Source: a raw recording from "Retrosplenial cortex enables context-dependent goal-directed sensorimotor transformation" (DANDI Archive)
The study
Thirsty head-fixed mice can earn water by licking within 1 s of a 3 ms deflection of one whisker, but only while one of two background noises plays; the noises alternate every 20 trials. Licking after a tone is always rewarded. The authors ask how context changes the flow of cortical activity from sensation to movement.

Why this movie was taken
It is one of many widefield sessions in calcium-indicator mice and calcium-insensitive controls, not chosen for its content. Awake female RD051 has GCaMP6f in layer 2/3 excitatory neurons (line inferred); brighter means more population calcium, but blood volume and movement also alter brightness. One panel shows left dorsal cortex through the skull as dF/F minus each pixel's 25th percentile (-1.4% black, +3.3% white), without haemodynamic or motion correction. Single cells are not resolved. Each of 200 frames averages 15 raw frames (0.15 s), 0-29.85 s; pixels 27.8 µm, picture enlarged 2x. The caption puts anterior right, midline at the bottom and non-brain at top right, but the view may be rotated or mirrored, so area positions are approximate. Brown noise (whisker rewarded): whisker deflection 2.9 s, first lick about 3.5 s, water; whisker deflection 20.2 s, no lick response; no-stimulus trial 29.3 s. Other movements are not listed.

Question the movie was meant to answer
Does cortical fluorescence change around whisker deflections and licking in the rewarded context, and if so where and when?

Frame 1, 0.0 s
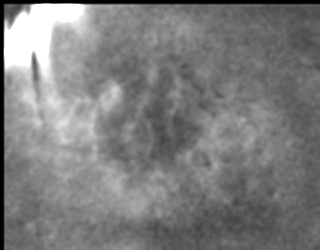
The dorsal cortex is in a quiet but not silent state, 2.9 s before the first whisker deflection, with brown noise signalling that a whisker touch can earn water. Layer 2/3 excitatory neurons and their overlapping dendrites and axons carry GCaMP6f, which brightens when spiking lets calcium in, so each pixel pools many cells.

In other work, a whisker deflection travels through brainstem and thalamus to barrel cortex, then within tens of milliseconds to secondary somatosensory and whisker motor cortex. If the animal licks, frontal and tongue-jaw motor areas are recruited and activity spreads widely. The test is whether these sensory and motor steps appear here; at 0.15 s per frame, the earliest steps will probably merge.

Now most of the cortex sits close to its low reference level, with weak, diffuse patches in presumed posterior and more anterior cortex around a dimmer central region. These probably reflect ongoing spontaneous activity or small movements, since no stimulus is listed yet. Branching lines resembling surface vessels cross the centre, so blood volume or slight brain shifts contribute to this pattern. The saturated, sharp-edged corner is probably tissue outside cortex or motion at an edge, rather than intense neuronal firing.

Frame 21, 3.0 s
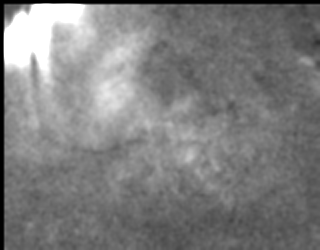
The cortex is not at rest before the whisker moves. Layer 2/3 populations probably pass through spontaneous or movement-linked activity: a patch in presumed barrel cortex brightens by 0.5 s and is largely gone by 1.1 s, then a broader rise peaks near 2.0 s in more central cortex and subsides from 2.5 s. Small vessel-like lines shift too, so blood volume and brain motion contribute.

At 3.0 s, about 0.1 s after the deflection, presumed barrel cortex and, lateral to it, presumed secondary somatosensory cortex have each gained over 1%, while cortex just anterior stays dim. In other work a brief whisker deflection lights this focal pair, and calcium-insensitive mice show no such early response (PMC8285666); in two GFP control recordings from this study these sites gain 0.3% or less at this moment. Whisker-evoked firing is therefore likely. However, barrel cortex flared a little more strongly at 0.5 s and was raised at 2.4 s, so this one trial cannot prove an evoked response. A small anterior-medial spot lies well lateral and posterior to where whisker motor cortex should be, nearer limb cortex. No lick has occurred, and there is no cortex-wide rise yet.

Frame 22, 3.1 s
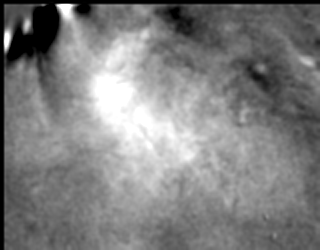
Sensory cortex becomes much more strongly active before the first lick. Presumed barrel cortex brightens past the display ceiling, and a continuous band forms from it toward anterior-medial cortex, where limb and trunk are probably represented. A weaker rise spreads through central and frontal cortex, including presumed whisker motor cortex, while the far lateral margin dims.

Because GCaMP6f rises within tens of milliseconds, growth this long after a 3 ms touch suggests continued firing. Recurrent excitation could sustain it, but so could new sensory input from whisking or body movement preparing the lick. Tissue at the posterior-lateral edge swings from saturated bright to dark, and paired dark and bright marks appear elsewhere, so the animal probably moved. Movement matters: in a GFP control mouse from this study, these areas brighten by about 1–3% over the same few tenths of a second, most toward the midline and front. The weak frontal rise here cannot be separated from that. The compact band can, because it gains at least 2% in barrel cortex and has a sharp lateral focus the control lacks.

The anterior-medial spot seen at 3.0 s merges with the end of this band rather than marking whisker motor cortex.

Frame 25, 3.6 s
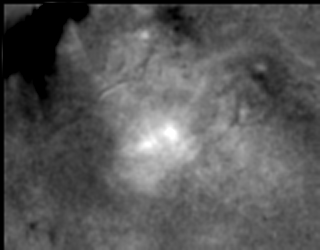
Activity moves out of presumed barrel cortex into more central cortex before the first lick, at about 3.5 s. By 3.3 s a larger population anterior-medial to barrel cortex exceeds the display ceiling, with a medial lobe, while the barrel patch is still bright; it then fades below its pre-touch level by 3.6 s. The central population shrinks by 3.5 s and is down to two small foci by 3.6 s.

Its place, between barrel cortex and the midline, suits limb or trunk sensorimotor cortex. Probably the mouse moved its limbs or posture while preparing to lick, sending proprioceptive and touch signals there; corticocortical drive from barrel cortex is also possible. The barrel patch's fall within 0.5 s argues against long recurrent firing.

Presumed tongue-jaw and anterolateral motor areas also rise, by roughly 1–1.7% between 2.9 and 3.3 s, just before the lick. That could be lick-related firing, but GFP control recordings from this study rise by a similar 1.2–2.4% there before the first lick, so a motor signal cannot be claimed. The darker mark farther out is at the lateral margin and probably reflects displacement. Posterior cortex darkens by 3.6 s; reduced firing, early absorption or displacement could contribute.

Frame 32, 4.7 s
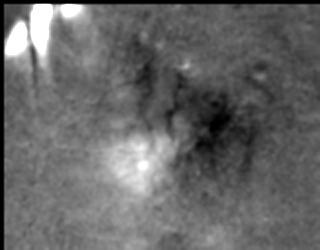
Central sensorimotor cortex becomes active again after the first lick, so the earlier shrinkage was a dip and movement preparation alone cannot explain its activity. The patch regrows by 3.9 s and peaks near 4.1 s; its area then shrinks, but its posterior-medial core is still strong at 4.7 s. This posterior-medial shift could reflect changing input from forelimb toward hindlimb or trunk as the mouse adjusts posture while drinking; this is a guess, as no body movements are listed.

Near the midline, two patches brighten by 4.3 s, then weaken. Medial motor or retrosplenial firing is possible, but GFP control recordings from this study brighten strongly along the midline around licking, so blood or movement could account for it.

The dark patch at the far lateral margin lies outside the expected tongue-jaw areas and is probably displacement. Presumed tongue-jaw cortex is instead the dark zone lined by vessel-like branches, anterior-lateral to the central patch. It rose to about 2% before the lick, falls from 3.9 s and is darkest at 4.7 s, a plausible delay for increased blood volume after earlier activity, which could also mask calcium signals during licking.

The posterior-lateral edge's abrupt flip to saturation indicates movement, which may also alter this pattern.

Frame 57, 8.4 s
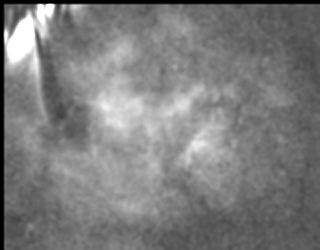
Central sensorimotor cortex stays active through 5.3 s, then goes dark by 5.8 s as its blood supply apparently catches up. Branching dark lines appear where the patch had been, then give way to diffuse darkening that is deepest near 6.6–7.1 s and clears by about 7.4 s. This sequence fits functional hyperaemia: active neurons dilate nearby vessels, and extra haemoglobin absorbs light in surface vessels, then tissue. In GFP control recordings from this study, central cortex goes through the same branching, then diffuse, darkening about 2 s after movement starts, so no drop in firing is needed, although one could add to it here. A local, delayed response strengthens the case that activity preceded it.

The posterior-lateral edge settles by about 5.6–5.9 s. The mouse probably stopped moving just as the patch ended, consistent with movement-related input.

Tissue along the anterior-lateral margin brightens at 5.3–5.8 s in the strip that darkened during licking, so displacement is likelier than firing.

New activity begins at 7.4 s without a listed stimulus. A narrow central focus peaks near 8.0 s along a vessel-like line, and by 8.4 s a rise spans lateral and central cortex, reaching about 2.5% in presumed barrel cortex: probably spontaneous or movement-linked activity, perhaps with blood-volume rebound.

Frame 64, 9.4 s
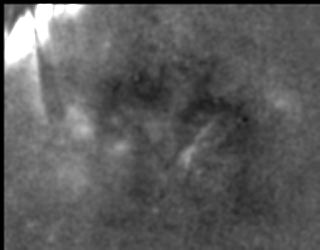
Activity shifts from the broad lateral-central rise to a compact posterior population, without a listed stimulus or lick. The broad rise flattens by 8.7 s and is mostly gone by 9.0 s, faster than blood volume usually recovers, so spontaneous or movement-linked firing now seems likelier than the blood-volume rebound I suggested.

By 9.0 s neurons light up where posterior cortex had been dark. Their peak moves toward the medial-anterior end of the patch by 9.2 s, then fades through 9.4 s, while a weaker patch lies more medially. Paired posterior foci could be visual areas, or the posterior edge of barrel cortex; the map is too uncertain to decide. A slight change at the bright edge means movement may contribute.

From 9.2 s, lateral-central cortex darkens in two zones partly overlapping the earlier rise. The roughly 1 s delay suits hyperaemia, but a pause in firing could add to it. Such unprompted local events show why one trial cannot establish a whisker response.

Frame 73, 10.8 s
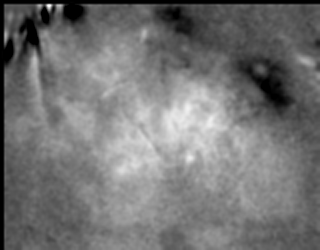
Spontaneous activity passes between cortical populations, then becomes widespread as the mouse apparently moves. At 9.6 s the posterior foci are joined by a central one, which by 9.9 s grows into a patch while the most posterior focus goes dark. By 10.1 s a second patch brightens posteriorly near the midline, perhaps in retrosplenial or visual cortex; the central patch elongates anteriorly by 10.2 s, then lateral-posterior cortex near barrel and secondary somatosensory areas becomes brightest by 10.5 s. Shifting participation of connected areas fits quiet wakefulness, but whisking or small limb movements could also drive it.

By 10.8 s central and medial cortex brighten together. The strongest part lies close to presumed tongue-jaw sensory cortex, with a second patch posterior-medially in presumed limb or trunk cortex, so an unlisted orofacial movement is as likely as a limb movement. The posterior-lateral edge flips from saturated to dark and vessel edges shift, suggesting a movement that could bring both motor-related and sensory drive. Because the edge was steady through 10.5 s, the earlier rise is harder to blame on displacement. The abrupt dark patches at the anterior-lateral margin are probably displacement.

The central dark zones had cleared by 9.9 s, as renewed firing overtook any remaining absorption.

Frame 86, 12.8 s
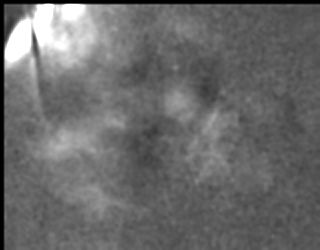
Cortical activity moves from central sensorimotor cortex to a broad posterior network, with no listed stimulus or lick. The 10.8 s rise stays in two central patches through 11.1 s, becomes a looser central-lateral arc by 11.4 s and mostly fades by 11.7 s. A second rise then spans lateral to medial posterior cortex at 12.2 s, sparing most anterior cortex, and breaks into weak patches by 12.8 s. It includes presumed barrel cortex, which reaches about 2.5% without a listed touch, and a patch near the midline in presumed retrosplenial or visual cortex. The bright posterior-lateral edge is nearly steady during this rise, so displacement explains it poorly. Input from a movement probably drove the first rise; the second may reflect whisking, arousal or spontaneous drive across sensory and posterior association areas. A barrel rise of this size shows how large an unprompted event can be.

The anterior-lateral margin's dark patches vanish between 11.1 and 11.4 s as the posterior-lateral edge begins to return, as displacement would predict.

Central dark zones at 12.8 s could be delayed hyperaemia or reduced firing. Posterior-lateral cortex stays bright beside the edge, possibly late local activity, though residual movement could contribute.

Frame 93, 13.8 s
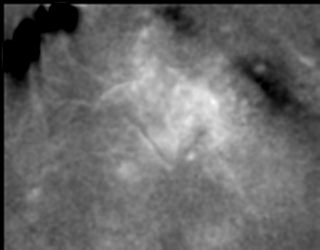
Presumed tongue-jaw sensorimotor cortex becomes strongly active, with no listed stimulus or lick. The posterior network flickers and fades after 12.8 s. By 13.5 s a lateral-central population brightens, and by 13.7 s the rise extends anteriorly as an arc. At 13.8 s it merges into a large, stronger patch whose peak lies farther anterior, close to tongue-jaw sensory cortex and reaching toward its motor counterpart, while the posterior-lateral edge flips from saturated to dark.

This repeats the 10.8 s sequence, suggesting a recurring brain state or movement; from its place an orofacial movement, perhaps chewing or an unlisted lick, is a reasonable guess. Because the rise precedes the flip, it could include motor preparation or small movements; sensory feedback probably joins at 13.8 s, when paired vessel edges show that displacement also distorts the pattern. The darkening of the anterior-lateral margin returns with it, again mainly displacement.

A thin dark line sharpens in central cortex between 13.1 and 13.5 s. The same line had been brighter than its surroundings from about 6.6 to 12.6 s, so this reversal is likelier a small shift of a fixed vessel than dilation. Tissue beside the edge dims, rebrightens at 13.2 s and dims again, making pulsation or motion likelier than local activity.

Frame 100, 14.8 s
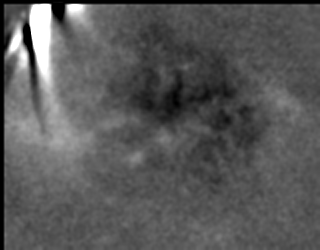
The large patch, centred on presumed tongue-jaw sensorimotor cortex, holds its peak through about 14.0 s, then shuts down quickly. A compact posterior-medial population flares with it, possibly trunk or association cortex. Both weaken at 14.1 s and the large patch is nearly gone by 14.4 s, a fall compatible with firing stopping and GCaMP6f releasing calcium. The posterior-lateral edge returns part of the way over the same time, so the mouse probably ended a movement, though loss of displacement exaggerates the drop. Darkening at the anterior-lateral margin vanishes too, again indicating motion.

Weak central and lateral populations linger to 14.7 s. By 14.8 s a broad, branching dark zone covers much of the former patch while the edge has nearly settled. As after licking, delayed hyperaemia is likely: it forms about 1 s after the patch's peak and over the same ground. GFP control recordings from this study darken by up to about 1% in one frame, so this step, of about that size, does not require neurons to fall silent, although fading calcium probably also unmasks absorption already present.

The thin dark line at the patch's medial border disappears during the movement, so displacement explains it well.

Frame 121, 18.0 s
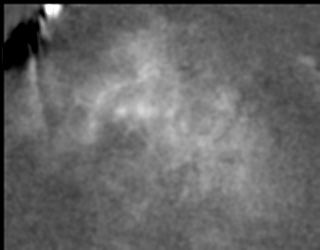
Presumed tongue-jaw and anterolateral motor cortex, strongly active at 14.0 s, now goes through its deepest dark phase so far, then becomes active again. By 15.2–15.5 s the former patch has sunk below the display floor while the posterior-lateral edge is nearly steady, with small branches reaching from its lateral border. This delay fits hyperaemia and supports the earlier patch as largely neuronal, although suppressed firing may deepen it.

Neurons inside the dark area can still fire: at 15.6 s a compact lateral-central population flares for about 0.2 s, too local and brief for blood clearance. At 15.9 s the edge flips to dark and sharp vessel lines appear, so the mouse probably moves; two near-midline patches brighten, but control mice do the same when they move, so firing there is uncertain. A compact posterior-medial patch then lasts from 16.0 to 16.4 s, perhaps limb or trunk input, while the dark zone becomes broad again by 16.5 s.

Between 17.0 and 17.4 s central and anterior cortex change from dark to bright with the edge nearly steady, suggesting renewed firing more than blood clearance alone. By 18.0 s the rise spans lateral to medial central cortex, including presumed barrel cortex, before the second whisker deflection. A bright lateral arc partly follows the earlier vessel line, so its shape may be vascular.

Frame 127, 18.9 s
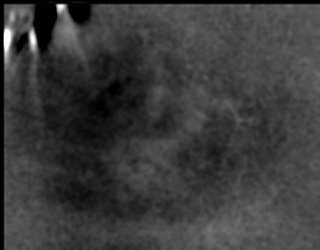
Activity narrows from a broad network to a compact central-to-posterior-medial population, then collapses, with no listed stimulus or lick. At 18.1 s the rise spreads medially, but sharp vessel lines and an anterior-lateral dark patch point to brain displacement, so a body movement probably contributes. Both largely vanish by 18.3 s, while two foci stand out and join by 18.5 s into a band. That persistence supports real firing, perhaps limb or trunk sensory input during a posture change. The band weakens through 18.8 s, as expected when firing falls and GCaMP6f releases calcium.

Presumed barrel cortex already dims from 18.5 s, and by 18.9 s darkness surrounds the band's faint remnant. It is deepest where the lateral arc was bright, so delayed hyperaemia is plausible, but the abrupt last step is too fast for blood alone. A shared pause in firing, or movement, since the posterior-lateral edge is still changing, probably adds to it. The second whisker deflection, 1.3 s away, may therefore meet an unsettled baseline.

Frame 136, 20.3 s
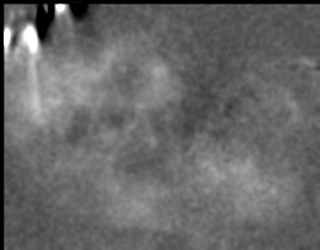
Presumed secondary somatosensory and barrel cortex become active around the second whisker deflection (20.2 s). A compact posterior-lateral patch, nearest secondary somatosensory cortex, brightens at 20.1 s; at 20.3 s barrel cortex has climbed by nearly 2% in two frames, and a weaker rise covers posterior-medial and anterior-medial cortex. As at 3.0 s, this whisker sensory pair takes part, which strengthens the whisker-evoked reading. However, the 20.1 s frame averages across the deflection and secondary cortex was already creeping up, so the rise could have begun beforehand. No saturated band has formed, but cortex starts from a dark level, so the final brightness understates the gain. Changes at the posterior-lateral edge suggest movement, although the lateral margin does not darken as it did at 3.1 s.

Before this, central-lateral cortex sank below the display floor by 19.2 s with the edge steady; vessel branches at 19.4 s fit hyperaemia after the 18.5 s band. Presumed tongue-jaw cortex flared weakly at 19.1–19.2 s. A stronger lateral-central flare then grew from 19.5 to 19.7 s and apparently passed to tongue-jaw cortex by 19.8 s, too briefly for blood clearance, so spontaneous firing probably continued. The touch therefore met an unsettled cortex.

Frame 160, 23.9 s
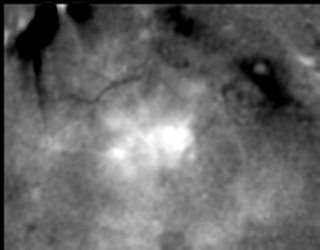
Barrel and secondary somatosensory cortex complete a brief rise after the touch, but cortex does not enter the strong central activity seen after the first one, and no lick follows. Barrel cortex peaks at 20.4 s, having gained about 2.3% since 20.1 s, as steep as the first response, then falls to its reference level by 20.7 s. Central cortex stays at a modest 1% or so for the next three seconds. The difference fits stronger recruitment when the mouse acts, but two trials cannot separate touch, licking and posture.

Posterior neurons flare at 21.5 s without a listed touch while the edge is steady. They lie behind barrel cortex, where a focus appeared at 9.0 s, and barrel cortex itself barely changes, so this event does not weaken the whisker-evoked reading. Activity then appears near the posterior midline at 22.1 s, perhaps in visual or retrosplenial cortex, broadly in lateral-central cortex at 22.6 s, and as separate foci at 23.3 s: probably spontaneous activity or whisking.

At 23.9 s the central sensorimotor patch exceeds the display ceiling without a listed lick. The edge flips to dark, vessel lines sharpen and the anterior-lateral margin darkens, so body movement probably drives limb or trunk cortex, with displacement distorting the pattern and perhaps producing the midline brightening.

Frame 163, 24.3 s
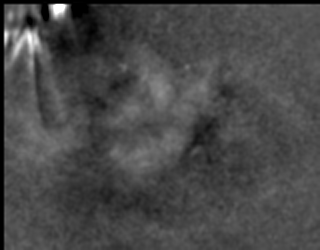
Central sensorimotor cortex stops firing strongly within about 0.3 s, apparently as a brief body movement winds down. The posterior-lateral edge returns only part of the way by 24.0 s and a few vessel lines persist, but darkening at the anterior-lateral margin has largely faded, while the central patch still exceeds the display ceiling at two foci. Displacement has therefore shrunk while the core has not, so limb or trunk neurons probably outlast the main movement briefly through sensory feedback or GCaMP6f's slower decay. The peak also moves medially within the patch, suggesting changing input as posture settles. By 24.1 s weaker foci remain, and by 24.3 s only a faint arc and lateral remnants, a fall compatible with calcium leaving the indicator.

The broad medial rise fades sooner, halving by 24.0 s, so more of it may have been motion.

A dark streak along the patch's anterior border sharpens by 24.1 s. Early vessel dilation is possible, but an adjoining bright mark and the edge's incomplete return suggest residual displacement. Medial darkening by 24.3 s may reflect reduced firing or absorption following earlier activity.

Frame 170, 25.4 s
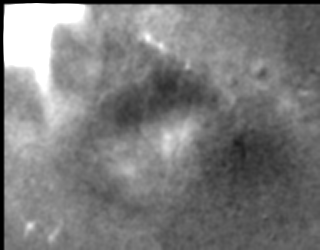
Central cortex passes through a quiet phase, then a lateral-central population becomes active, followed by a different movement with no listed touch or lick. The last arc fades by 24.6 s and darkness spreads through central cortex. Hyperaemia after the 23.9 s patch may contribute. At 24.9 s a compact population brightens within it, where flares also broke through at 15.6 and 19.7 s. It sits anterior to barrel cortex, between the whisker and tongue-jaw areas, so face-related sensory input or spontaneous firing is likely. Too local for blood clearance, it fades within about 0.3 s, as calcium would. An anterior-lateral streak appears beside it, but it follows the margin that shifts with every movement, so it is probably displacement.

At 25.2 s the edge saturates widely and vessel outlines appear everywhere, so the brain shifts. Central sensorimotor neurons probably join then, with two foci by 25.4 s, as limb or trunk input arrives. The anterior-lateral margin now brightens instead of darkening, suggesting displacement in another direction. The broad brightening could combine arousal with displacement or altered light, and the dark band beside the central foci may also be partly displacement.

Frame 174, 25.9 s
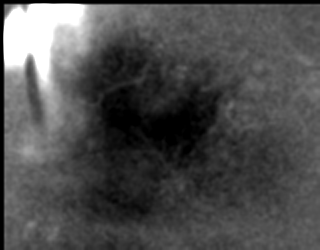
Central sensorimotor cortex stays active just past the body movement, then shuts down. At 25.5 s its two foci join into one patch, and by 25.6 s the posterior-lateral edge settles and most sharp vessel marks vanish, yet the patch persists with its peak now posterior-medial. Displacement therefore cannot explain its core; the shift probably reflects limb or trunk input changing as posture settles. Only a remnant is left at 25.8 s, compatible with calcium leaving GCaMP6f. Lateral and anterior-lateral brightening drops with the edge's return, so much of it was motion, and the dark band beside the patch lightens over the same time.

By 25.9 s a large lateral-central zone, including presumed barrel cortex, sinks close to or below the display floor. Delayed hyperaemia after the bouts since 23.9 s is plausible: the fall, under 1% per frame, is no faster than the darkening in GFP control mice from this study. A vessel-like line staying brighter than the tissue around it is not what engorged surface vessels would show, so deeper absorption, a residual shift or a shared pause in firing may contribute. The movie cannot tell these apart.

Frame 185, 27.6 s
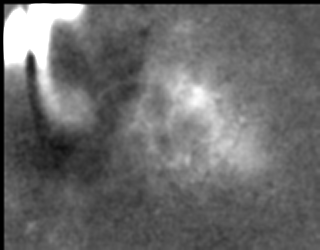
Lateral-central neurons resume firing while surrounding cortex is still dark, and presumed tongue-jaw cortex then becomes strongly active without a listed touch or lick. At 26.3 s a compact population flares inside the dark zone while the posterior-lateral edge is steady. It lies where the 15.6, 19.7 and 24.9 s flares appeared, between the whisker and tongue-jaw areas. Blood clearance would hardly be so local or repeat in one spot, so brief face-related or spontaneous firing is likelier.

The flare fades by 26.6 s as much of the surrounding darkness lifts. Control mice recover from blood-driven darkening about as quickly, so this speed does not separate hyperaemia from a firing pause. A branching dark remnant shrinks more slowly through 27.0 s, as hyperaemia would.

A short rise reaches tongue-jaw cortex at 26.9 s. Weak activity then gathers anterior-medially, probably in limb or trunk cortex, through 27.3 s. At 27.6 s tongue-jaw sensory cortex climbs abruptly by nearly 3%, its strongest rise in the clip so far, with a weaker rise in presumed tongue-jaw and anterolateral motor areas. An unlisted orofacial movement could drive it. Posterior tissue darkens as the edge changes shape, so movement probably adds displacement.

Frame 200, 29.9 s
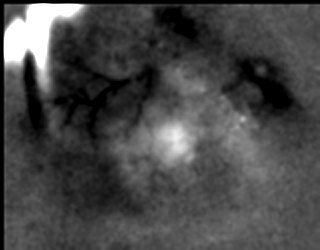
Activity circulates among sensorimotor populations through the no-stimulus trial at 29.3 s, so strong cortical activity here needs no whisker touch. A compact population near presumed tongue-jaw sensory cortex exceeds the display ceiling at 27.9 s and is dark by 28.4 s, early for hyperaemia alone, so reduced firing probably contributes. Presumed barrel cortex then flares at 28.8 s without a listed touch, perhaps through whisking, alongside a posterior-medial to central band that outlasts it. The posterior-lateral edge is nearly steady through 29.1 s, favouring real firing.

At 29.4–29.6 s presumed tongue-jaw motor and anterolateral motor cortex reach their highest level of the clip, about 2.2% and 1.5%. The recording lists a lick after the clip, so this could be motor preparation; the anterior-lateral margin darkens at the same time, so movement may contribute. By 29.9 s only a compact central focus stays strong, while dark vessel branches cover presumed barrel cortex about 1 s after its flare, which fits hyperaemia, although displacement may sharpen them.

Across this clip the two touches give the steepest barrel rises, but unprompted rises are nearly as large, and movement accompanies licking, so neither response can be established without averaging trials.

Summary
Layer 2/3 excitatory neurons in awake dorsal cortex report pooled spiking through GCaMP6f, while blood absorption and brain movement also alter the signal. The cortex was never at rest: presumed barrel cortex flared at 0.5 s and a broader rise peaked near 2.0 s. After the 2.9 s touch, presumed barrel and secondary somatosensory cortex brightened at 3.0–3.1 s, then activity spread to central, probably limb or trunk, cortex by 3.3 s, with a smaller rise in tongue-jaw and frontal areas. Central activity dipped around the first lick, returned from 3.9 s and lasted to 5.3 s. Dark vessel branches followed at 5.8 s, as expected if active tissue draws in blood.

Strong activity recurred without a listed touch or lick, often with signs of movement. At 23.9 and 25.5 s it lay in central cortex; at 10.8, 14.0 and 27.6 s it was strongest near presumed tongue-jaw cortex. Around the unlicked 20.2 s touch, barrel cortex gained about 2.3% between 20.1 and 20.4 s from a dark baseline and was back to reference by 20.7 s. Activity continued through the no-stimulus trial.

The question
The movie answers partly. Fluorescence changes around both touches: presumed barrel cortex makes its two steepest rises of the clip at 2.9–3.1 and 20.1–20.4 s, at least 2.2% and about 2.3%, although the 20.1 s frame may begin before the deflection. Around licking, the most distinct change is central, at 3.3 s before the first lick and 3.9–5.3 s after it. Tongue-jaw and anterolateral motor sites rise by 1–1.7% just before the lick, but GFP control recordings rise as much, so this is not evidence of firing. The cause stays open: barrel cortex also rose at 0.5, 8.4, 12.2 and 28.8 s, and central cortex at 23.9 s, with no listed trigger. One lick and one non-lick trial, uncorrected for blood or motion, cannot separate touch, licking and posture, and the other context is not shown.

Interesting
1. Sensorimotor cortex repeatedly activates as the brain shifts, sometimes starting earlier (13.5 s) or ending later (25.6 s), centrally or near the tongue-jaw areas. It may carry movement preparation and feedback from limbs, trunk or mouth. Tongue-jaw and anterolateral motor areas also peaked at 29.4–29.6 s, with a lick listed after the clip. Confidence: moderate for a movement link, low for the body part. Test: film face and body, map areas by touch and regress movement onto fluorescence.

2. Darkening follows activity by roughly 1–2 s, sometimes along vessels (5.8, 14.8–15.3, 29.9 s). GFP control mice show the same sequence, so much of it is probably blood, perhaps with firing pauses. Brief flares broke through at one lateral-central spot at 15.6, 19.7, 24.9 and 26.3 s, so neurons still fire beneath it. Confidence: moderate to high for blood, low for pauses. Test: add haemoglobin-sensitive reflectance imaging and electrical recording.

3. The anterior-lateral margin darkens during licking (3.1–4.5 s) and again without listed licks (10.8, 13.8, 15.9, 23.9, 29.4 s), always in the same shape. It lies outside the expected tongue-jaw areas, so displacement of a fixed structure is likeliest. Confidence: high for displacement, low for its source. Test: register frames and film the jaw.

